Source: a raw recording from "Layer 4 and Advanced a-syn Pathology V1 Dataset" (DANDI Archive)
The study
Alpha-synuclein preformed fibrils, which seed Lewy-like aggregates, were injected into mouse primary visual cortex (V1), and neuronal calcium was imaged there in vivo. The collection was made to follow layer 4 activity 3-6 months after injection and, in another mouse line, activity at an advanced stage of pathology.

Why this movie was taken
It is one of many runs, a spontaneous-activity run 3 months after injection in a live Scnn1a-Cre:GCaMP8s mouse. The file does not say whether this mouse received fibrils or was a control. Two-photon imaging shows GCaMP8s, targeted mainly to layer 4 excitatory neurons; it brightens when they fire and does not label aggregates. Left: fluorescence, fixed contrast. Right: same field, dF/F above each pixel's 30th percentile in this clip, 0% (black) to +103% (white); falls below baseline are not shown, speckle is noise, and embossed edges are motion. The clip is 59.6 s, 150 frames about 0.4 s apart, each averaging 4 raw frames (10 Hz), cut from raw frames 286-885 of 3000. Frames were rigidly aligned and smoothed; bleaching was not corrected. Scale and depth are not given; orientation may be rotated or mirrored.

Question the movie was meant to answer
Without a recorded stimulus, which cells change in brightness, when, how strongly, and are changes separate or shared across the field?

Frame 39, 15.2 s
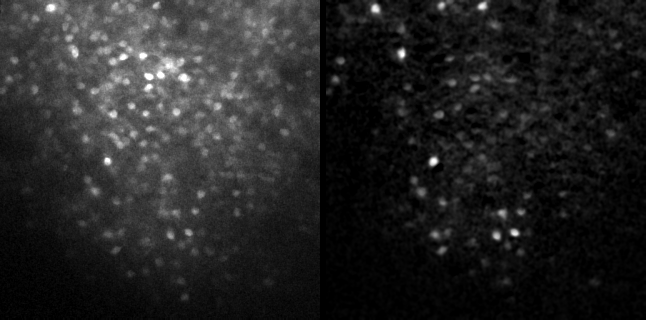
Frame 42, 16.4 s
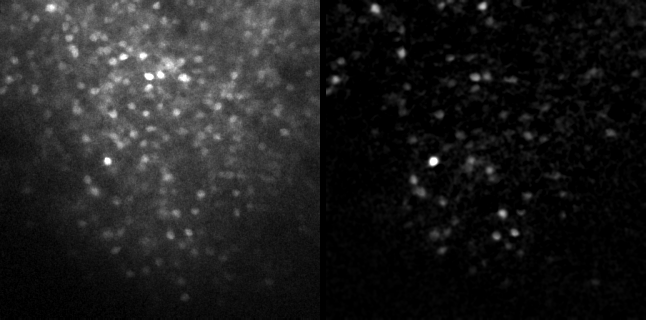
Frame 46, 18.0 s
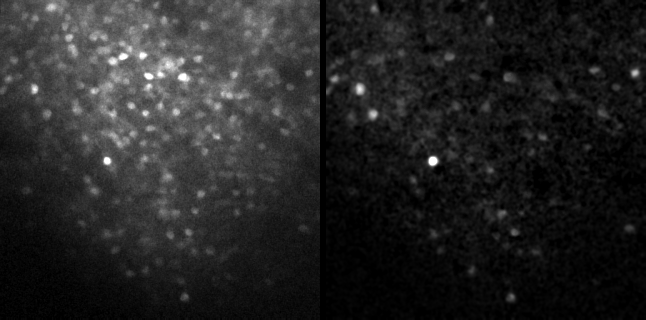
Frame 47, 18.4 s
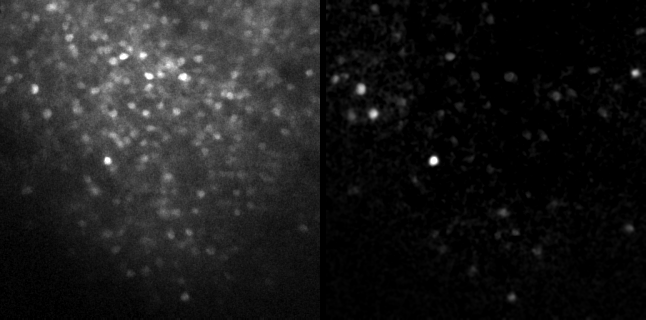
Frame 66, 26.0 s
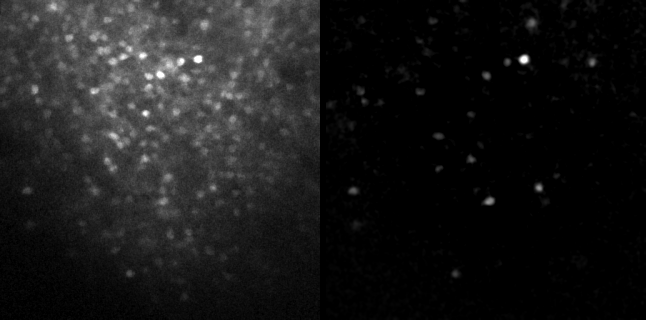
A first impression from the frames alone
The active set is replaced near 19-21 s, and early dark spots become middle-period active cells. Seen: the side neuron dims from ceiling at 19-20.8 s, the neuron beside the bright cluster climbs, and mid-field groups jump at 20.4 s. At least two sites that were dark in the first 7 s (the future ceiling neuron and a spot above the side neuron) are bright from about 20 s and remain visible for many seconds. Part of the darkness is expected, because long activity raises a pixel's 30th percentile. Inference: a cortical state switch, or a lasting axial step that changed which somata were in focus. These make different predictions, and a step would affect many of the movie's apparent bursts.

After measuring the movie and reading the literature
Active cells change over during tissue jitter
In one unstimulated mouse, about a quarter of the measured visual-cortex neurons dimmed and a smaller group brightened over a few seconds around 19 s, while the tissue was jittering, and this recording cannot fully separate a real shift in activity from a small change of focus.

The cells in this field hold one brightness pattern for the first 16 s and another from about 21 s. Of 244 measured somata, 66 fall and 17 rise by more than 0.12 dF/F. Pattern dissimilarity at 18-19 s is the largest in the clip, survives sub-pixel realignment and exceeds all 1000 timing shuffles. Its size is less exceptional, just under the shuffle maximum, and other boundaries also move many cells. An earlier break at 15.2 s was alignment rounding.

The two early dark sites are cells at their own baseline while the field was brighter; the percentile display makes them dark.

What was seen is a gradual changeover: 23% complete by 18 s and 91% by 21.6 s, with no more than 20% in one 0.4 s frame. It coincided with tissue jitter. What is untested is the cause. No z-stack, structural channel, pupil or running record exists here.

For activity: the same somata stay visible with the same shapes, vertical position recovers before the fallers do, and background structure peaks near 32 s. Against: inactive structure changes most at this break, and background change predicts about 45% of the variance of the largest-change cells. Regression is fragile: 55 of 86 changed cells survive a one-component correction with xy, 35 of 86 a three-component one, and the break itself falls just below its null in two models (PC1-3 alone, xy alone). Regression can also remove real shared activity, so this does not prove focus change. I put activity as the main cause at about 55% and axial displacement at about 35%.

Could processing have produced it? The four-frame averaging could blur a step shorter than 0.4 s, not create a change lasting seconds. The dF/F display explains the dark spots only; measurements used the fluorescence panel. Alignment and single-plane sampling can contribute. The 600-of-3000-frame excerpt prevents asking how unusual the event is in the full run.

Raw breaks occur in 3 of 5 other movies and marginally in a fourth, but 0 of those 3 survive all corrections. They warn of a shared artefact as much as they replicate.

The nearest paper opened, PMC11136495, already reports intermingled neurons positively and negatively tied to walking, whisking and pupil. Layer 4 locomotion responses are also known. What remains is one unconfirmed layer 4-targeted example, with nothing to say about alpha-synuclein.

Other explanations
1) Axial displacement dominates (about 35%). For: inactive structure changes most here; jitter is present; losses outnumber gains; the brightest third lose contrast (median log2 -0.26); 51 of 86 changed cells drop out under the strictest regression. Against: at most 20% of the change falls in one frame, soma shapes are kept, and the background course does not match. Gradual axial drift is not excluded. In rec_16238917 this rival is stronger: quiet-cell r 0.70, and 16 of 96 changed cells survive.
2) Slow decline from the clip start (contributing). 32 of 68 fallers were already declining, and fallers outnumber risers at 8 and 12 s too; this also weakens the fallers-first order. It does not explain the 17 risers or the recovery of the side neuron.
3) Chance overlap of independent transients (under 5%): 0.98 against a shuffle maximum of 0.65, though change size alone is only near the shuffle maximum.
4) Lateral misalignment or rounding: explains 15.2 s, not the 19 s break.
5) Percentile display: explains the dark spots; the change is present in the raw panel.
6) Fibril pathology: not testable; injection status is not stored.

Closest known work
Nearest: PMC11136495 (opened, passages read): two-photon mesoscope imaging of awake mice; neurons positively and negatively correlated with walking, whisking or pupil are intermingled across dorsal cortex, and activity looked similar with and without online z correction. Same: opposite-signed groups in spontaneous recordings. Differs: layer 2/3, with behaviour measured. What would be left as new is only an example in layer 4-targeted cells, with no behaviour to confirm it.
PMC5289925 (opened, passages read): significant locomotion correlations of V1 excitatory neurons run from -0.30 to 0.81, with stable modulation over 14 days. Differs: no single turnover.
PMC5030095 (opened, passages read): layer 4 excitatory locomotion responses resemble layer 2/3; excitatory cells largely non-responsive in darkness. Same layer; no set replacement in the passages read.
PMC7318612 (opened, passages read): axial motion alters brightness in awake V1; somata are said to change relatively little over a few microns. Bears on the rival.
PMC8643497 (opened, passages read): fibril-seeded mice show more spontaneous and whisking-linked activity in somatosensory layer 2/3. Differs in area, layer and readout.

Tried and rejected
15.2 s break as biology: rejected, rounding. Lateral shift as the whole cause: rejected by realignment; xy regression leaves 1.07 against 1.09, so a shift-correlated part cannot be ruled out. Same cells across runs: no field match (best correlation about 0.09). First sub-pixel script failed. Jitter as a general trigger: r 0.40, p about 0.12 in the main movie; 0.71, p about 0.04 in other6; 0.29, p about 0.00 in other2 although its peaks fall in low-jitter periods; 0.18 and 0.19, not significant, in other4 and other3. Replication of a real swap: withdrawn. Fallers-first as a mechanism: not kept.

